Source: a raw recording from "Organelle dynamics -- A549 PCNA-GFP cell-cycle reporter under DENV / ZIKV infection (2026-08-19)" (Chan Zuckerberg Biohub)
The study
Live A549 human lung adenocarcinoma cells, with PCNA endogenously tagged with GFP, were left uninfected or infected with Dengue or Zika virus at MOI 5 and imaged in 3D on the mantis label-free and light-sheet microscope. The collection has 25 fields per condition (70,000 cells seeded per well), pairing a cell-cycle reporter with label-free images.

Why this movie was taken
It is one uninfected control field, from well B2. Left: fluorescence, white = PCNA-GFP, a reporter of DNA replication foci in S phase. Right: label-free phase of the same field, one plane. There are 67 frames, 30 min apart, from 5 h to 38 h after the other wells were infected; 0.227 µm per pixel. Fluorescence is a projection that may not span the cells' full depth, reduced in size and shown at gamma 0.55 with fixed contrast; the brightest parts can saturate. Bleaching, drift and focus are uncorrected. No channel marks infection, and the virtual-stain channels are not shown. Fields of one well can overlap, so they are not independent replicates. The field was not chosen for what it shows.

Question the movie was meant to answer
Without virus, how do the PCNA signal and the cells' appearance, number and position behave over these 33 h, as a baseline for the infected wells?

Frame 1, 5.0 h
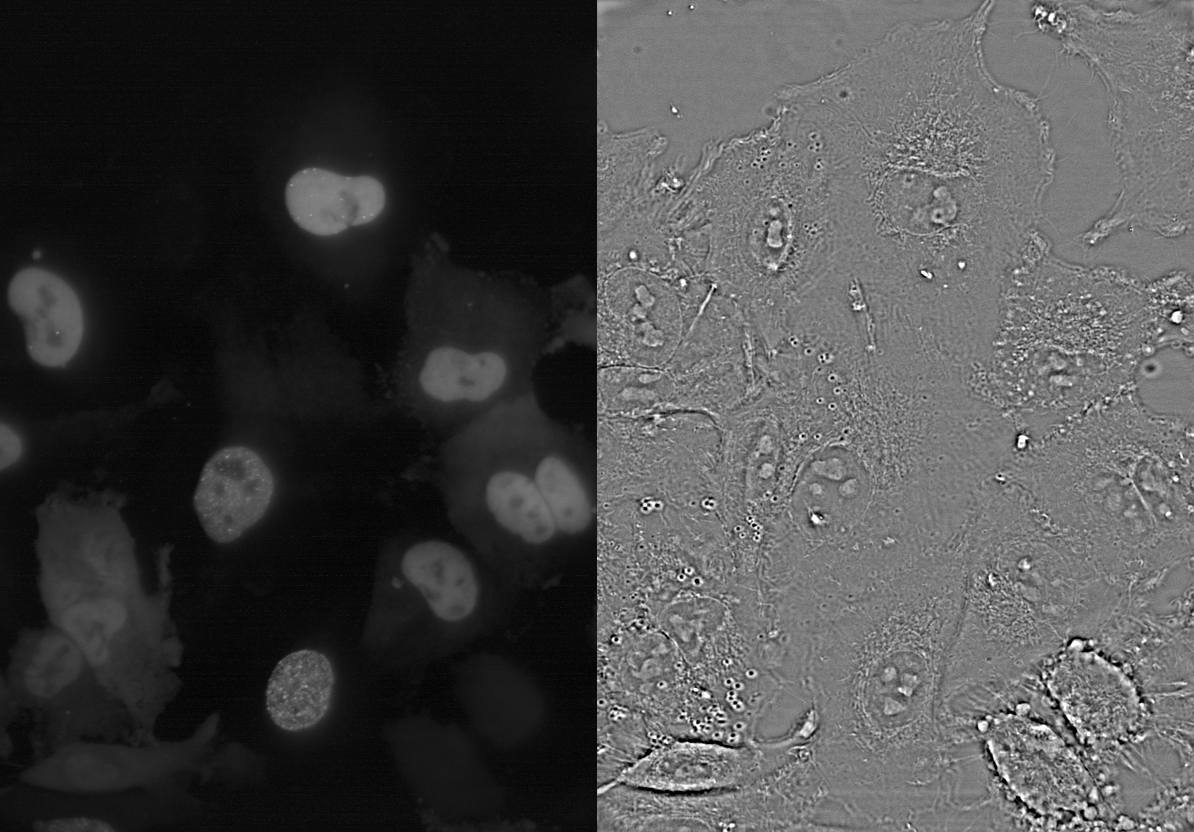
These A549 lung epithelial cells carry GFP on PCNA, the sliding clamp that encircles DNA and tethers polymerases at replication forks. Outside S phase, PCNA is mostly diffuse in the nucleoplasm; during S phase, it gathers into foci where clusters of forks are working, many and fine early, fewer and larger later. Without virus, this field asks how the cells cycle, move and survive on their own, as a baseline for Dengue and Zika infection.

The population is unsynchronised. Two nuclei, one central and one below it, are filled with PCNA puncta and are replicating DNA. The large lobed nucleus near the free edge is smooth with a few sharp dots, so it may be entering or leaving S phase. Other nuclei hold diffuse PCNA that spares the nucleoli, consistent with G1 or G2, which one frame cannot separate. Several nuclei visible in phase have almost no PCNA signal, from low expression, quiescence or lack of the tag. A few cells have weak signal through the cytoplasm too.

Most cells are flat and spread, with open substrate still ahead of their lamellae. Two adjacent thick, rounded cells with thin fibres are perhaps recently divided daughters; later respreading would support that.

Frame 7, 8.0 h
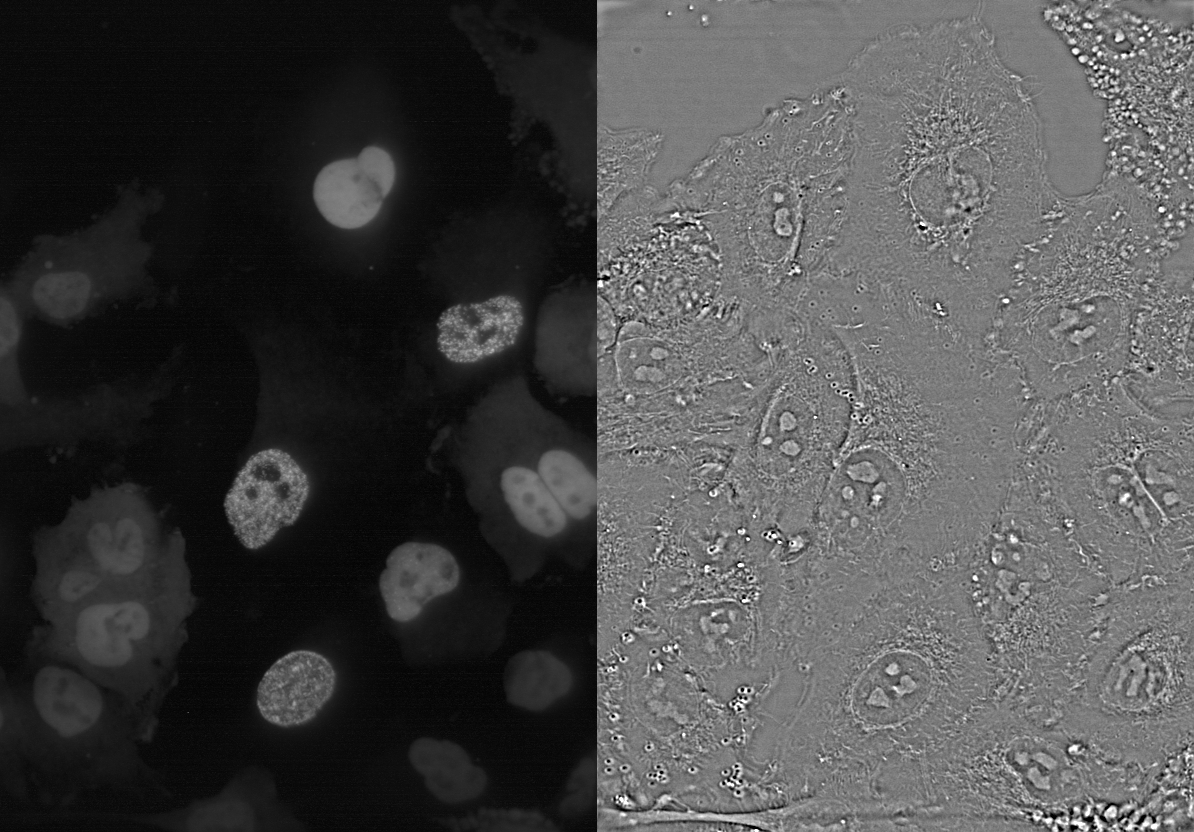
One cell crosses from G1 into S phase here, while others leave mitosis at the field margins. In the cell at upper right of the group, smooth PCNA turns faintly grainy by 6.0 h and forms bright foci throughout the nucleus, outside the nucleoli, by 6.5 h, as clamps load at newly fired origins. Its earlier diffuse state was therefore G1. The central nucleus sharpens its weak puncta within the first half hour and holds them, so it had probably just begun S. The nucleus below stays punctate. The lobed nucleus loses its few dots and stays smooth, favouring S-phase exit into G2.

At the left margin, a smooth nucleus is intact at 6.0 h. By 6.5 h its PCNA fills a thickened cell with no nucleus, at 7.0 h the cell blebs, and from 7.5 h a small nucleus re-imports PCNA: a division, although the edge hides part of it. At the upper right margin a lamella retracts to fine fibres at 7.0 h and a blebbed cell with diffuse PCNA respreads by 8.0 h, probably another mitotic exit.

The two rounded cells flatten within half an hour, and their PCNA concentrates in small nuclei that enlarge, supporting recent daughters whose mitosis was not seen.

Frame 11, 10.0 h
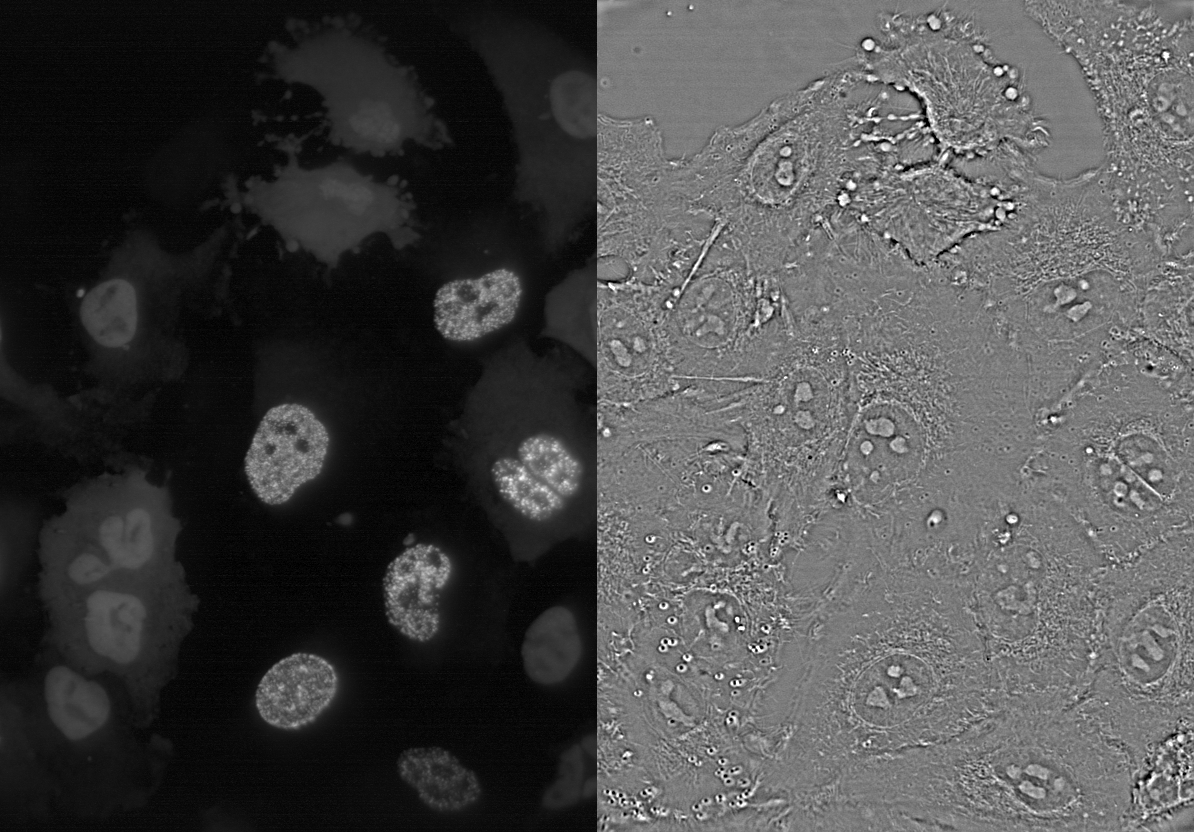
The large lobed cell at the free edge divides, confirming that its smooth nucleus was in G2. The nucleus is intact at 9.0 h; by 9.5 h the cell has rounded up on retraction fibres and its PCNA is diluted through the whole cell, so the nuclear envelope has broken down. A faint dark central bar is probably the condensed chromosomes, which exclude PCNA. By 10.0 h two daughters with blebbed margins are already flattening, and PCNA is slightly enriched in each small nucleus as import resumes. Their resemblance to the first rounded pair strengthens that reading.

Three more cells enter S. The nucleus below and right of centre turns grainy by 8.5 h and punctate by 9.0 h. The paired nuclei stay mostly diffuse until 9.5 h, then both fill with foci by 10.0 h; this synchrony suggests a binucleate cell sharing cytoplasmic S-phase signals. The dim nucleus at the bottom, one of the rounded pair seen at 5.0 h, is smooth at 9.5 h and punctate by 10.0 h, so its G1 lasted only about 5 h or slightly more. The three cells already replicating keep their foci.

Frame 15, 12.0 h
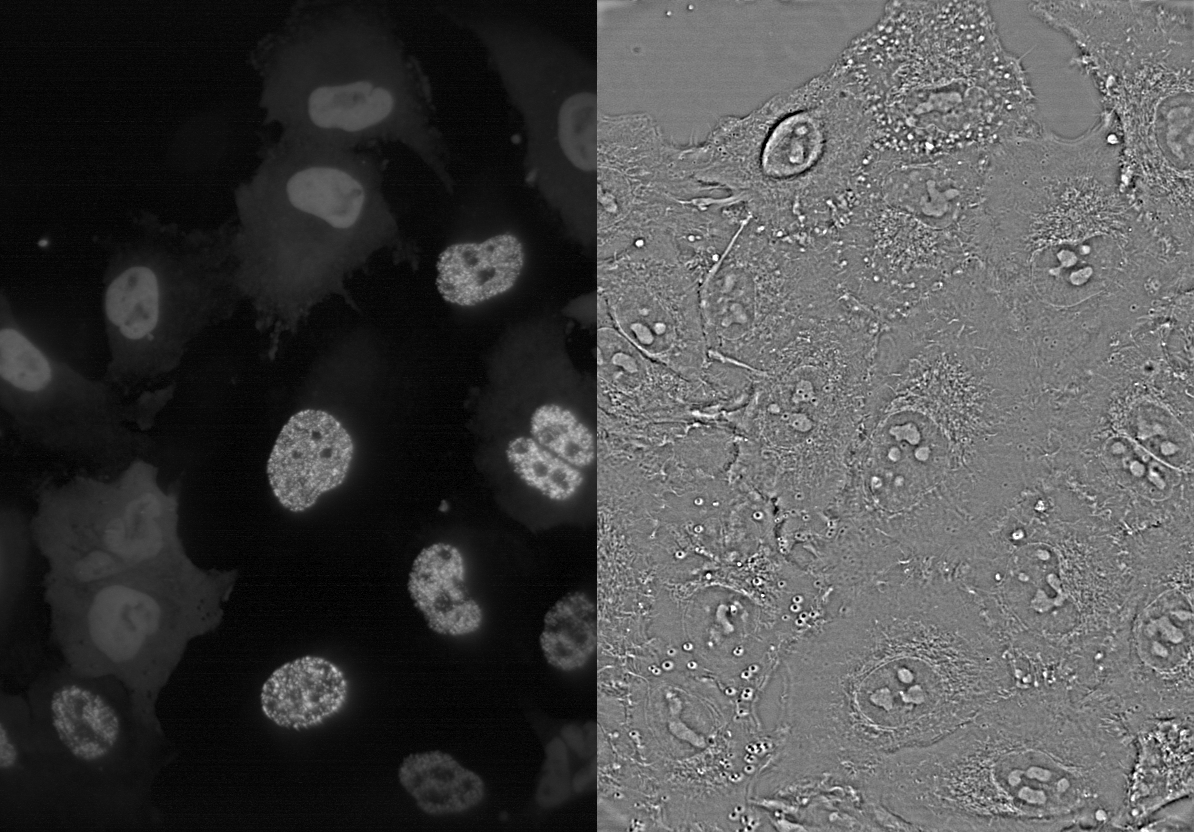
Two more cells fire origins and enter S, while the newborn pair rebuilds its interphase nuclei. The nucleus at the right margin, diffuse at 10.0 h, is grainy by 10.5 h, and the lower-left nucleus goes from smooth at 11.0 h to punctate at 11.5 h. Both were therefore in G1, and each transition fits within one frame interval. The right-margin nucleus is the second of the rounded pair seen at 5.0 h, so these sisters entered S within about half an hour of each other, after a short G1 of roughly 5 to 5.5 h.

The edge daughters lose their blebbed margins and spread over 1 to 2 h as PCNA moves from cytoplasm into enlarging, smooth nuclei. They show no foci, as expected in early G1.

S phase progresses slowly by comparison. The central nucleus has kept fine puncta for about 7 h, whereas the one below it now has coarser, brighter foci, suggesting later S. The paired nuclei stay matched as their bright clumps soften into a denser texture, supporting shared cytoplasm.

Beside the daughters, a PCNA-poor cell develops a thick phase contour around its nucleus. Its nucleoli persist, so it may be thickening locally, but mitosis is not shown. A smooth nucleus at the left margin moves back into view.

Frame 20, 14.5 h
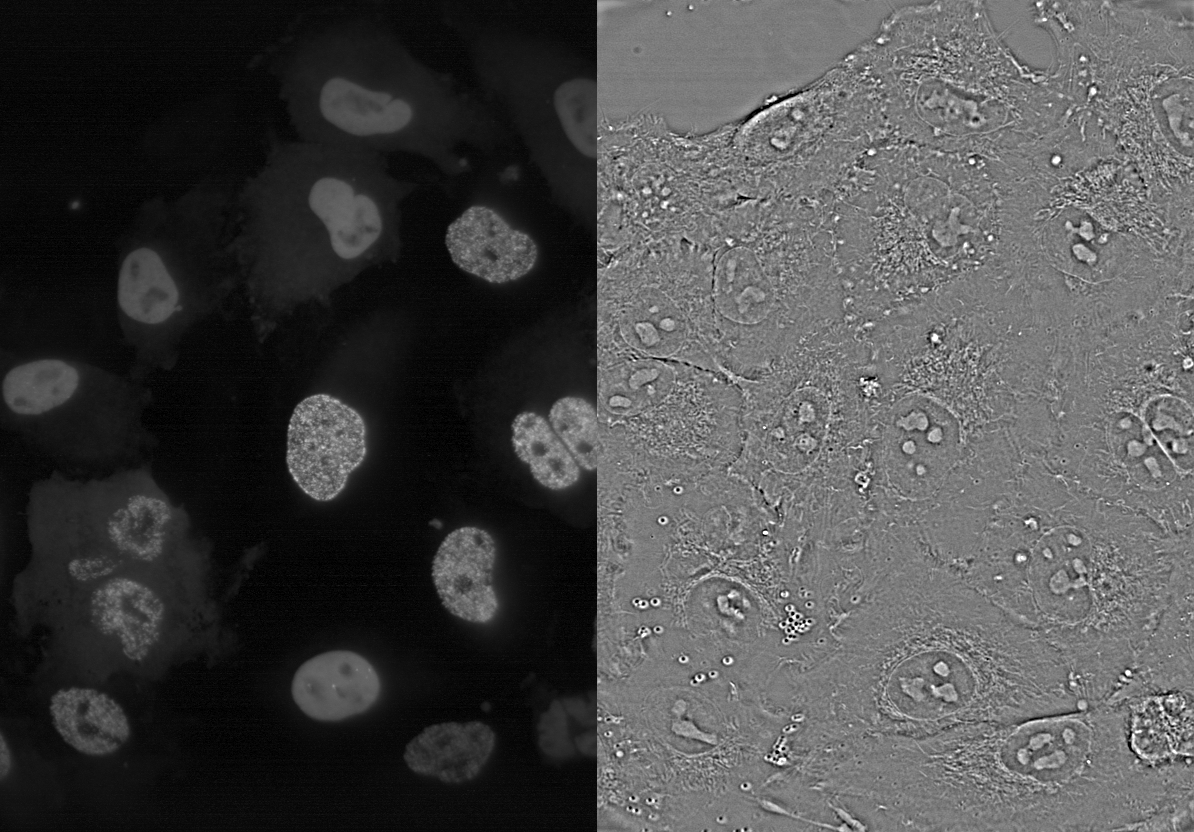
One cell finishes S phase while its neighbour starts. In the lower of the two nuclei replicating since 5.0 h, PCNA gathers into fewer, larger, brighter foci at 13.0 and 13.5 h, the late-S pattern usually linked to heterochromatin. By 14.0 h it is smooth with a few residual dots: the clamps have been unloaded and the cell has entered G2. Its S phase therefore lasted at least 8.5 h, but its exit took under 30 min.

In the lower-left cell with cytoplasmic PCNA, the upper nucleus and a small fragment beside it gain foci by 13.0 h, and the larger nucleus by 13.5 h. They probably share a cytoplasm, with the fragment a replicating micronucleus, though two touching cells remain possible.

The central nucleus gains a brighter rim, suggesting mid-S. The edge daughters remain smooth, consistent with G1. The PCNA-poor edge cell flattens without dividing, supporting transient thickening.

A nearly PCNA-dark cell at the left margin very probably divides. Its nucleoli break up by 13.0 h, it is rounded with faint PCNA spread through it at 13.5 h, and by 14.5 h a flat cell there has a new nucleus with many small nucleoli. The field edge hides its sister.

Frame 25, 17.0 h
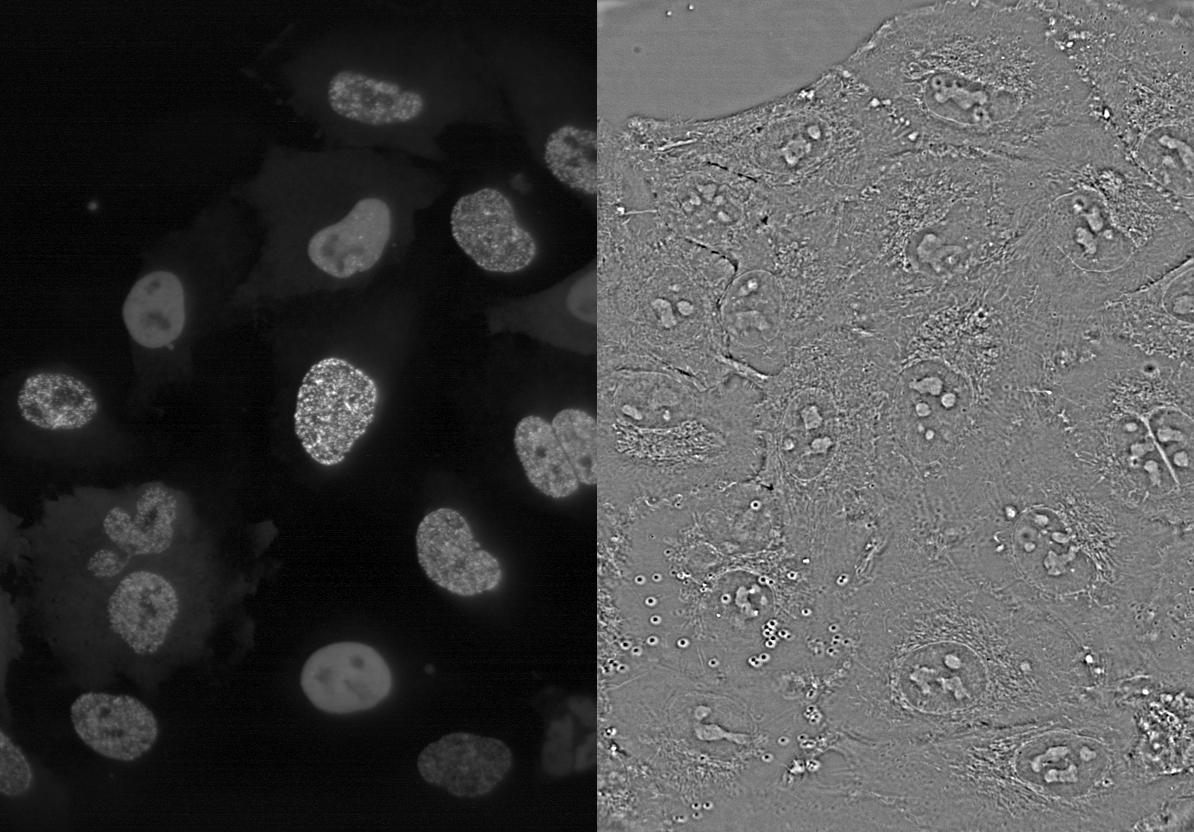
Three more cells cross from G1 into S, so the uninfected population keeps recruiting new replicators. The left-hand nucleus shows its first foci at 15.0 h and fills with them by 15.5 h. The nucleus at the upper right margin, in the cell that respread there at 7.5 to 8.0 h, is punctate by 15.5 h, after a G1 of about 8 h. The uppermost nucleus is the upper edge daughter born by 10.0 h; it stays smooth through 16.0 h and is punctate by 16.5 h, giving a G1 of about 6.5 to 7 h. Its sister just below is still smooth at 17.0 h, so the pair has already diverged.

The central cell moves deeper into S. After at least 12 h of continuous foci, its PCNA gathers from about 16.0 h into coarser, brighter clusters with a bright rim, probably as heterochromatin begins to replicate. The cell that left S at 14.0 h stays smooth and flat, so its G2 has lasted 3 h without mitosis.

In the lower-left cell, both nuclei and the fragment change together from sparse clumps to finer, fuller texture, favouring a shared cytoplasm. In phase, spreading cells close the small notch in the free edge, and no division is seen.

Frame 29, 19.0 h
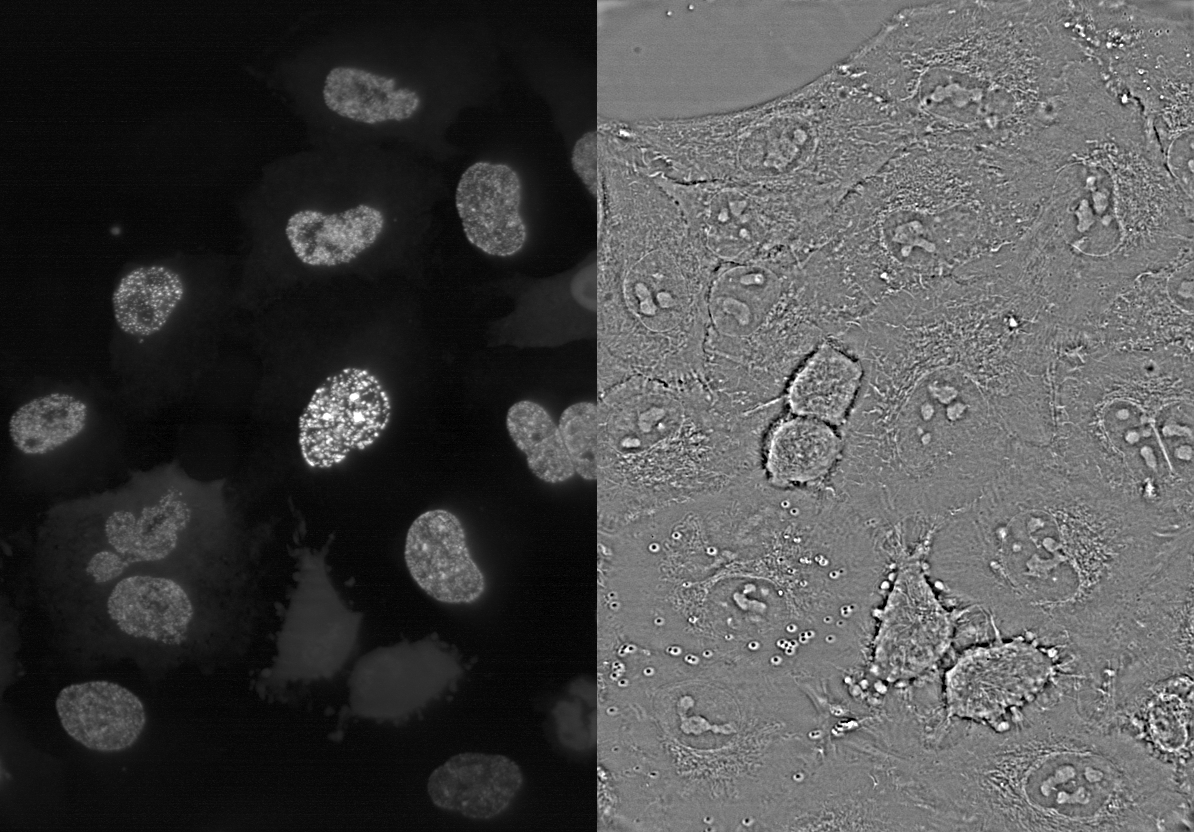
Two cells divide and two more enter S. The cell that left S at 14.0 h keeps an intact nucleus through 18.0 h. By 18.5 h it has rounded on retraction fibres and its PCNA is diluted through the cell, so the envelope has broken down; by 19.0 h two blebbed daughters are spreading. Its G2 therefore lasted about 4 to 4.5 h.

A PCNA-dark neighbour left of centre also rounds by 18.0 h and is two cells by 19.0 h. This rules out quiescence for this cell and favours low expression or a missing tag, so PCNA undercounts the cycling cells.

The lower edge daughter starts replicating by 17.5 h, one hour after its sister, so their G1 phases lasted about 7.5 to 8 and 6.5 to 7 h. The upper left nucleus, re-formed after the division at the left margin near 7 h, stays smooth through 18.5 h and has full foci by 19.0 h. Its G1 lasted about 12 h, so the wait before S varies widely between lineages while the onset itself stays abrupt.

The central nucleus gathers PCNA into a few large clusters by 19.0 h, suggesting late S after at least 14 h of replication.

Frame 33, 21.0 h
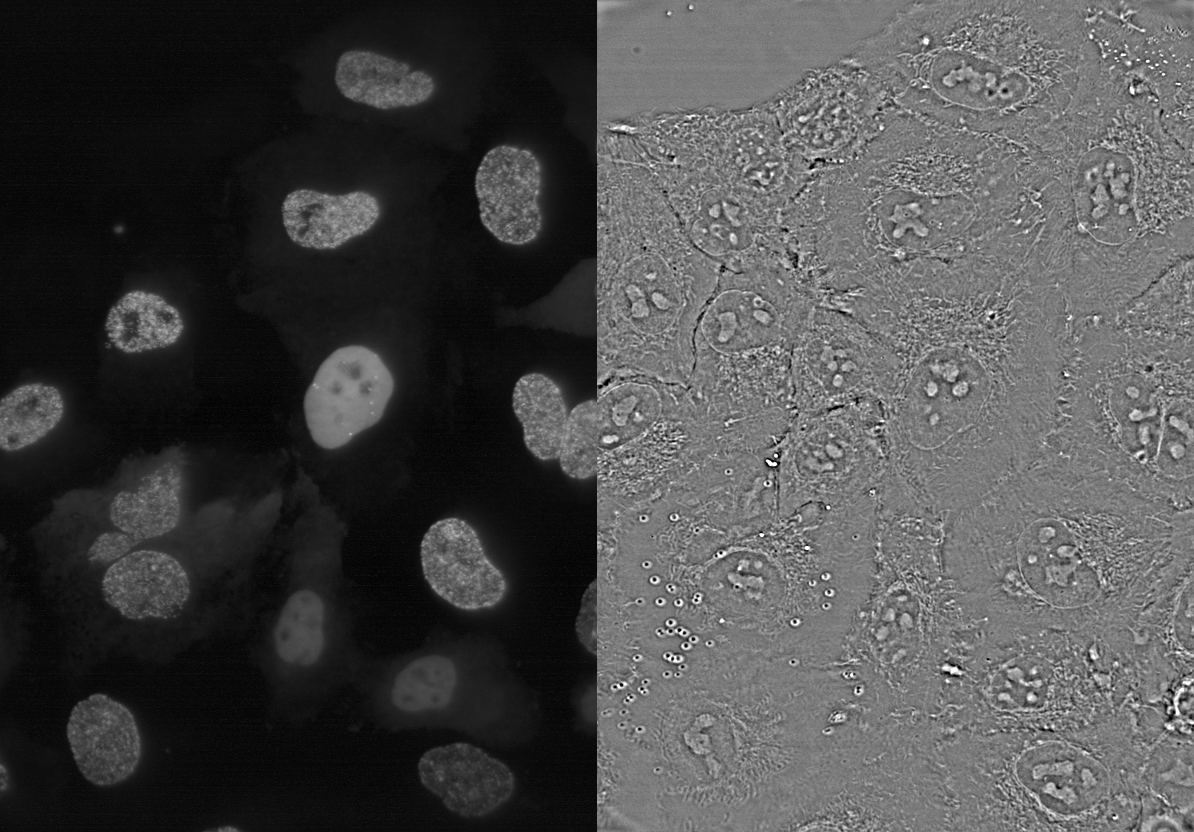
The central cell finishes S phase, and it shows how abruptly replication ends after a long run. Through 20.0 h its PCNA gathers into coarse, very bright clusters while the nucleoplasm between them darkens, as expected if much of the clamp pool sits on late-replicating DNA. At 20.5 h only scattered large foci remain over a brighter diffuse background, and by 21.0 h the nucleus is smooth with dark nucleoli and a few tiny dots. The clamps have probably been unloaded back into the soluble pool as the cell enters G2. Its S phase lasted at least 15 h.

A second PCNA-poor cell, at the free edge, is flat at 19.5 h, rounds by 20.0 h and leaves two small nuclei in flattening cells by 21.0 h, so weak signal again fails to mark quiescence. The PCNA-positive newborn pair begins nuclear import by 19.5 h, loses its blebs and spreads with smooth nuclei, consistent with early G1. The other PCNA-dark daughters flatten too. The remaining replicating cells keep their foci.

